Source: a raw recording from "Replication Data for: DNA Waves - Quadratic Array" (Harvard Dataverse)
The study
Cell-free polymer biophysics. The authors drive solutions of purified, stained DNA by pressure through a square array of fixed micropillars and film them. DNA length (1 to about 166 kbp), concentration, buffer and pressure vary between recordings.

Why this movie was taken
It is one of many in the collection, not chosen for what it shows, and may be uneventful. The sample is 20 kbp DNA, 422 ng/uL, in 5x TE with beta-mercaptoethanol (inferred 3%). The file name gives driving pressure as 0 to 2000 mbar; when it changed is unknown, and flow direction along the channel is not recorded. Widefield fluorescence, 10x, mid-array (inferred). Grey is DNA-bound dye (YOYO-1 per the paper); brightness roughly follows local DNA amount and illumination. Pillars (about 18 um pitch) and walls are dark. Single molecules are not resolved. Whole recording: 475 frames, 63.1 ms apart, 0.00 to 29.93 s, about 2.13 um/pixel (inferred). Raw frames (19 ms exposure) were averaged in equal time bins, blurring fast motion, and resized from 512 to 384 px. Fluid can pass several pillars between frames. One fixed contrast, gamma 0.8; brightness is not comparable between movies.

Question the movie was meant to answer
Does the distribution of DNA fluorescence among the pillars change during a recording with changing pressure, and if so when, where and in what pattern?

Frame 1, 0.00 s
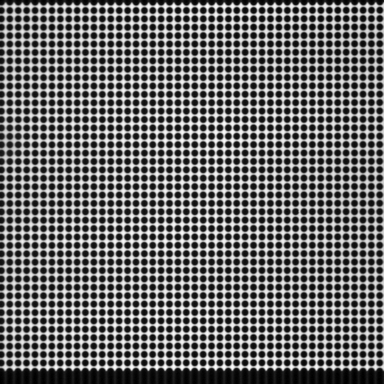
The system is a crowded solution of purified 20 kbp DNA, with no cells, pushed by pressure between fixed pillars. Each molecule is about 7 µm along its contour but folds at rest into a random coil less than a micrometre across. Longer λ DNA at 400 ng/uL in the same buffer is about four times above its overlap concentration (PMC10893274). By scaling, I estimate about twice for 20 kbp at 422 ng/µL, so neighbouring coils interpenetrate but are probably only weakly entangled, while salt in the 5x TE screens much of their charge repulsion. Flow through the narrow gaps can stretch these chains, and thermal motion recoils them. If stretching outpaces relaxation, the solution stores elastic stress, which in other polymer flows can destabilise the stream and redistribute the polymer. The experiment asks whether changing pressure does this here, probably less readily than with longer DNA, which relaxes more slowly.

At present the DNA fills the array almost evenly. YOYO-1 signal is similar from one side wall to the other, with no clear bands, waves or depleted zones. The wider spaces between four pillars are brighter than the necks between two, as expected from open fluid area plus optical blur. A weak dim patch at one edge of the field could be uneven illumination or debris rather than depletion. One averaged frame cannot tell resting DNA from DNA in steady, uniform flow.

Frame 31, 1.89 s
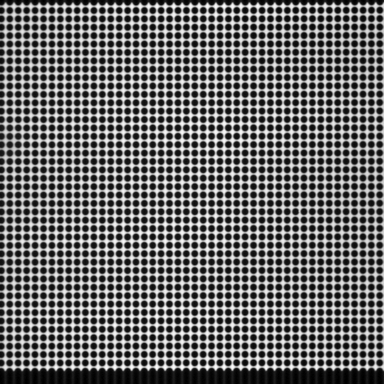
The DNA solution is almost certainly at rest for most of these 1.9 s. YOYO-1 signal stays even among the pillars from wall to wall, and from one view to the next its local level varies by only about 0.1%, with nothing travelling. Perfectly uniform flow could look the same in principle, but the same solution filmed at steady 500 or 1000 mbar is visibly streaked, so such stillness fits unpressurised coils. In the last view, at 1.89 s, the whole field dims by about 1%, which is more than any earlier fluctuation and may be the first sign of a disturbance.

The faint dim patch at the edge of the field stays beside the same pillars. In a resting solution depleted fluid would stay put too, so this does not yet separate depletion from uneven illumination or stuck debris. Until the last view the signal had fallen by only about 0.1%, so photobleaching is negligible.

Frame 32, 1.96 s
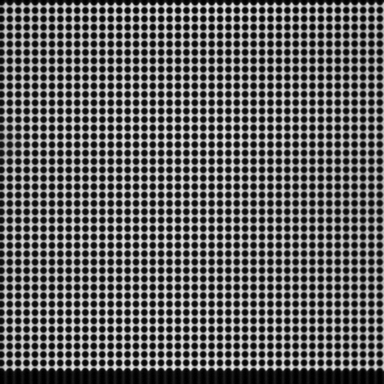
The DNA solution probably starts to flow here, as YOYO-1 signal falls across the whole field to about 10% below its resting level, most of it within 63 ms. The loss is uniform from end to end but not within each unit of the array. It reaches about 20% in the narrow necks that carry flow along the lanes, and only about 8% in the sheltered gaps between successive pillars of a row. A lamp fluctuation would scale necks and gaps of similar brightness alike, so the DNA itself or the fluid depth must be responding.

Diffusion is far too slow to remove DNA across the field in this time, and bleaching had been negligible. The likeliest cause is pressure switching on, with chains pulled through the necks stretching and aligning, which turns their bound dye relative to the light. Flexing of the channel under pressure could contribute. Only very faint mottling accompanies the drop, and no band or wave has formed. The dim edge patch keeps its place, favouring a fixed cause.

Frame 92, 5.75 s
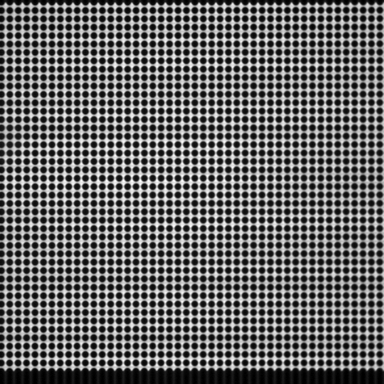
The flowing DNA solution is now in a lasting streaked state. It regains only about 40% of the signal lost at 1.96 s and then settles roughly 5 to 6% below its resting level, so the drop was no brief flicker. Within about 0.1 to 0.3 s of the drop, DNA-rich and DNA-poor streaks, each about one or two pillars wide and hundreds of micrometres long, appear along the lanes. They differ from the local average by up to about 8%, some thirty times the unevenness before flow began.

From about 3.3 s part of this pattern holds its place. One lane about a third of the way in from a side wall, and a band nearer that wall, stay about 4% DNA-poor, while lanes just past mid-array stay DNA-rich. Other streaks change completely between views, as expected if flow crosses the 0.8 mm field in about one sampling interval. At such speeds chains pass a pillar every few milliseconds, probably faster than they can recoil. Elastic stress could therefore sort the DNA among lanes, although an uneven supply from upstream would look similar. No regular wave is visible. The edge patch remains fixed.

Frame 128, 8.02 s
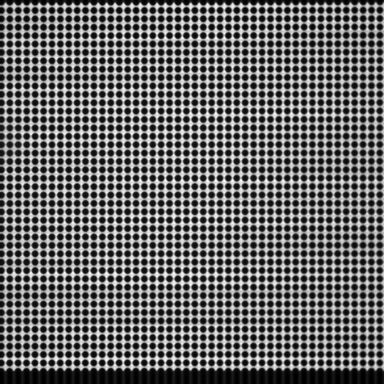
The DNA solution keeps flowing fast in its streaked state over these 2.3 s. Average YOYO-1 signal holds steady about 5 to 6% below the resting level, which fits constant driving. The DNA-poor lane about a third of the way in from one side wall, the poor band nearer that wall and the richer lanes just past mid-array all keep their places. Dissolved DNA is therefore distributed unevenly between lanes for seconds at a time, by about 4% either way.

Shorter streaks on top of this pattern differ from view to view. Their contrast is tens of times the frame-to-frame variation seen before flow began, so they are real. The flow replaces the whole field within about one or two sampling intervals, so they cannot be followed. Parcels of different concentration or chain alignment are probably being drawn out along the lanes. Steady lanes could come from elastic stress that keeps favouring certain paths, or from a fixed unevenness upstream. No regular, device-wide wave is visible, although oscillations faster than the sampling could be missed.

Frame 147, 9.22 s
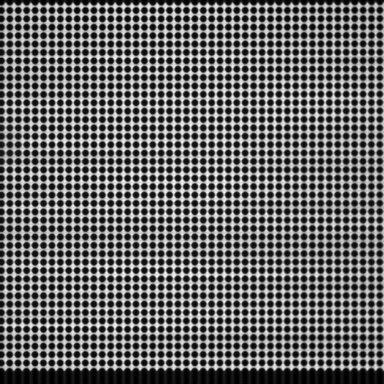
The DNA solution remains in the same fast, streaked flow over these 1.2 s. YOYO-1 signal is about 1% lower than at 8.02 s, within its present fluctuations, so it indicates neither DNA loss nor a pressure change. The same lane about a third of the way in from one side wall stays roughly 4% DNA-poor, while lanes near mid-array stay rich. Shorter streaks are renewed at every view without merging into a wave.

These 20 kbp chains relax sooner than λ DNA, for which 1.43 s has been measured (PMC10893274). I guess roughly a tenth to a few tenths of a second. In flow that crosses the field in about one or two sampling intervals, a chain meets a new pillar every few milliseconds and cannot fully recoil in between. Stress should therefore carry over from pillar to pillar, which makes disordered elastic fluctuations plausible. Yet the steady lanes show that much of the unevenness is fixed in place rather than fluctuating.

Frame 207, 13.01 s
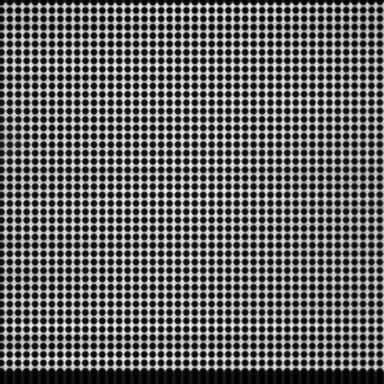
The DNA solution holds its streaked state for another 3.8 s, with no sign of settling or of organising into a regular wave. The DNA-poor lane and near-wall band and the richer lanes near mid-array are almost the same as in the previous interval, so these differences have now lasted about 10 s. Shorter streaks along the lanes are still replaced between views. The dim edge patch is beside the same pillars.

YOYO-1 signal declines by no more than about 1%. Fast flow renews the stained molecules many times over, so bleaching should be negligible and the level mainly reports the state of the passing solution. Its constancy suggests constant pressure.

The solution is therefore patterned but not periodic. Large-scale regular waves have been reported for longer λ DNA at high flow velocity in square arrays (PMC10893274). With 20 kbp chains, faster relaxation and less overlap may leave only irregular streaks, although this is a guess.

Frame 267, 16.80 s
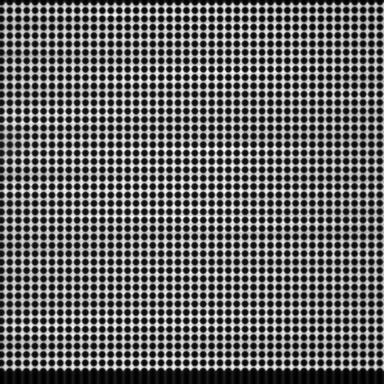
The flow of DNA solution begins to slow near the end of this interval. Until about 15.5 s it moves too fast to follow, probably above 6 mm/s. From about 15.8 s streaks can be followed between successive views, all moving along the lanes toward the end with the dim patch, at about 4 mm/s and then roughly 3 to 3.5 mm/s by 16.80 s. YOYO-1 signal starts to climb with this slowing, by about 2%. A falling driving pressure is the likely cause, although pressure is not recorded here.

The streaks become shorter and more distinct, partly because slower fluid is less blurred. Each is still only one or two pillars wide and up to about 10% richer or poorer than its surroundings. The DNA-poor lane a third of the way in from one wall persists beneath them. At 3 mm/s a chain meets a pillar every 6 ms, probably still too fast for it to recoil, so elastic stretching may continue to shape the streaks. No regular wave forms.

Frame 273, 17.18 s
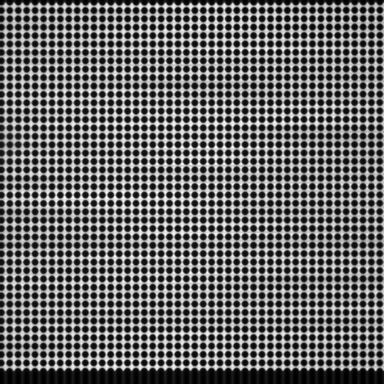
The DNA solution carries its streaks along the lanes over these 0.4 s at about 3 mm/s, toward the end with the dim patch. A DNA-rich stretch along one pillar row at 16.80 s has moved about 200 µm, past about eleven pillars, by the next view 63 ms later. The streaks therefore travel with the fluid rather than flickering in place, and those seen near mid-array at 17.18 s have flowed in since.

Diffusion cannot reshape a concentration difference several pillars long that quickly, so each streak behaves as a parcel of DNA-rich or DNA-poor fluid drawn out by flow. At this speed a chain meets a new pillar every 6 ms, probably faster than crowded 20 kbp DNA relaxes. Weak, disordered elastic fluctuations are then plausible sources of the streaks, although uneven mixing upstream remains possible. The DNA-poor lane a third of the way in from one wall still holds its place. The streaks neither grow nor organise into a regular wave.

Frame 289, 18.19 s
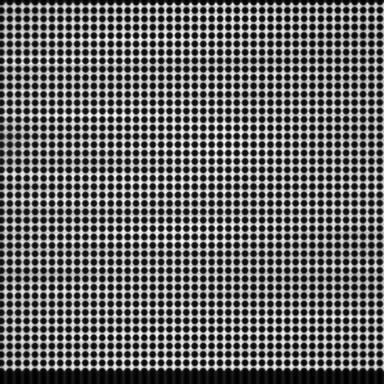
The flow of DNA solution slows further, from about 3 to 2 mm/s, still toward the end with the dim patch. YOYO-1 signal rises by about 2% over the same second, which supports the idea that fast flow was what held it down. The DNA-rich stretch near one side wall at 18.19 s, about a dozen spaces long, is one of many streaks now moving along the lanes with the fluid by about 130 µm between views.

The streaks are carried with little change of shape from one view to the next, so they are real parcels of richer or poorer solution rather than noise. Their contrast has not yet fallen, and the lane a third of the way in from one wall is still about 5% DNA-poor. At 2 mm/s a chain meets a pillar every 9 ms, probably still short of its recoil time. Chains stretched at successive pillars could keep generating the streaks, but flow could also be delivering unevenness made upstream. The frames cannot separate these. No regular wave forms.

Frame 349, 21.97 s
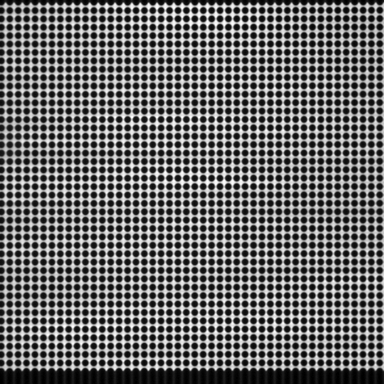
The flow of DNA solution slows steadily, from about 2 mm/s to 0.4 mm/s, and the streaks can be followed as they drift toward the end with the dim patch. The faint DNA-poor patches at 18.82, 20.08, 20.71 and 21.34 s lie in different rows because they belong to different fluid passing through. YOYO-1 signal recovers gradually as the flow slows, to about 2% below its resting level.

The lanes that had stayed DNA-poor or DNA-rich for many seconds lose their fixed positions during this interval, so that uneven distribution needed fast flow or a fast supply from upstream. The travelling streaks outlast it and weaken only slightly. As a chain's passage between pillars lengthens from about 9 to 45 ms, it has more time to recoil, so less elastic stress should be carried over. Remaining streaks may be concentration differences made earlier, which diffusion would erase only over minutes. No regular wave forms.

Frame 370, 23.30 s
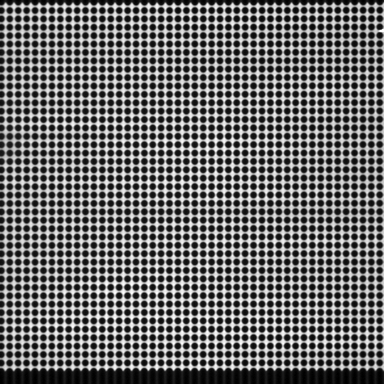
The DNA solution keeps slowing, from about 0.4 to 0.3 mm/s or less, and becomes smoother as it does. The remaining streaks drift toward the end with the dim patch and lose about a fifth of their contrast, while YOYO-1 signal rises another 1.5%, to almost its resting level. Falling pressure would explain both: chains that take about 50 ms or longer to pass each pillar can recoil more fully, and less elastic stress is left to stir the flow.

A compact object, much brighter than the solution around it, appears at 23.30 s in a lane between pillar rows near one side wall, cut off by the end of the field from which the fluid is arriving. It was absent 0.2 s earlier and is slightly elongated along the lane. It is probably a DNA aggregate or a dye-binding particle entering with the flow. A single particle is not redistribution of the dissolved chains; whether it keeps pace with the fluid or sticks will be informative.

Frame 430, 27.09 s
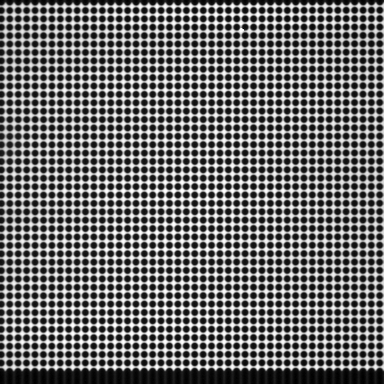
The DNA solution slows to a creep along the lanes. The bright particle moves inward toward the end with the dim patch, covering about 300 µm, and its speed falls from roughly 150 µm/s at first to about 40 µm/s after 25 s. From about 24.5 s faint texture in the surrounding DNA drifts at much the same speed, so the particle is mainly carried by the fluid rather than held back by pillars. Falling pressure therefore explains the slowing best.

YOYO-1 signal rises smoothly by about 3%, to slightly above its level before flow began. This is many times larger than the flicker. Relaxing chains could return bound dye to random orientations, but that should not lift the signal above its resting value, so slow recovery of the channel shape or slightly richer incoming solution may contribute.

The streaks fade into longer, weaker bands along the lanes, with no wave. A chain now takes about 0.1 to 0.4 s to pass each pillar, probably enough to recoil substantially, so little new elastic stress should build up. The dim patch stays put while fluid moves, so its cause is almost certainly fixed.

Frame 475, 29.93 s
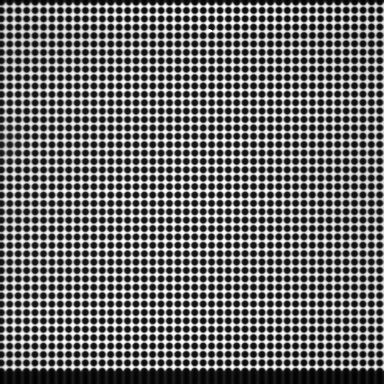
The DNA solution is still creeping along the lanes at the end, but is more uniform than during fast flow. The bright particle passes about four pillars (roughly 70 µm) at an average of about 24 µm/s, and faint texture in the surrounding DNA moves at nearly the same speed. The particle is therefore a fair marker of the fluid and is not lodging on pillars, and driving pressure is probably low or only residual.

Each chain now takes about 0.75 s per pillar, probably long enough for crowded 20 kbp DNA to recoil before the next. YOYO-1 signal levels off from about 28.5 s, some 3 to 4% above its level at the start. Weak bands along the lanes remain, at about half the contrast seen in fast flow, so mixing is not complete. With little stirring left, diffusion would need minutes to erase them.

Over the whole 30 s, the DNA went from uniform rest to a dimmer, streaked state within about 0.3 s of 1.9 s. It held persistent DNA-poor lanes until the flow slowed from about 15.5 s onward, and then smoothed and brightened. No regular travelling wave was resolved.

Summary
Crowded, purified 20 kbp DNA coils overlap in the channel. Flow past pillars can stretch and align them, while thermal motion recoils them. Until about 1.85 s the solution is still and even to about 0.1%. From 1.89 to 1.96 s YOYO-1 signal falls by 10%, more in the flow lanes than in sheltered gaps between pillars, and within about 0.3 s the DNA is streaked along the lanes. The signal recovers only partly, staying 5 to 6% below rest until about 15.5 s, while fluid moves too fast to follow, probably above 6 mm/s. The flow then slows continuously, from about 4 mm/s near 16 s to 2 at 18 s, 0.4 at 22 s and 0.02 at the end. The signal rises and streaks fade as it does. A bright particle entering at 23.30 s slows from about 150 to 24 µm/s and, from about 24.5 s, moves with the surrounding DNA. The DNA ends 3 to 4% brighter than at the start, with weak bands left along the lanes.

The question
Yes, the distribution changes. Flow start, probably the pressure step, turns even DNA into streaks one or two pillars wide and hundreds of micrometres long, up to about 8 to 10% richer or poorer than average. Part of the pattern is fixed. From about 3.3 s until the flow slows, a lane a third of the way in from one side wall, with a band nearer that wall until about 17 s, stays a few percent DNA-poor, and lanes just past mid-array stay rich. Other streaks travel with the fluid toward the end with the dim patch, as can be followed from about 15.8 s. Fixed lanes disappear by about 21 s and travelling streaks weaken after 22 s. The timing suggests a pressure rise near 1.9 s and a fall beginning near 15.5 s, but no pressure record confirms this. No regular wave is resolved, although oscillations faster than the sampling would be missed. Fluorescence may also reflect chain alignment, so the streaks need not be differences in DNA mass alone.

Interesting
1. The DNA dims when flow starts and brightens as flow slows, overshooting its initial level. Aligned chains could turn bound dye relative to the light, or pressure could change channel shape. Loss of dye from stretched chains is less likely, because tension strengthens YOYO-1 binding (PMC4557362). High confidence in the change, low in its cause. Polarised imaging, a flow-insensitive tracer and synchronised pressure steps would help.

2. The DNA divides into persistent lanes plus travelling streaks, without regular waves. Longer λ DNA at similar concentration forms regular waves in square arrays at high flow velocity (PMC10893274). Shorter chains relax sooner and overlap less, which may leave only disordered streaks, but uneven upstream supply could also produce them. High confidence in the pattern, low in an elastic origin. Dilute or shorter DNA at matched speed, and filming the array entrance at higher frame rate, would test this. Measuring the relaxation time would show whether chains recoil between pillars.

3. Weak bands remain after flow has nearly stopped, as if the solution keeps a record of earlier flow. Slow diffusion would preserve true concentration differences, whereas alignment should vanish within about a second. Moderate confidence that the remaining bands are concentration. Filming for several minutes after pressure is off would show whether they fade at the speed of diffusion.

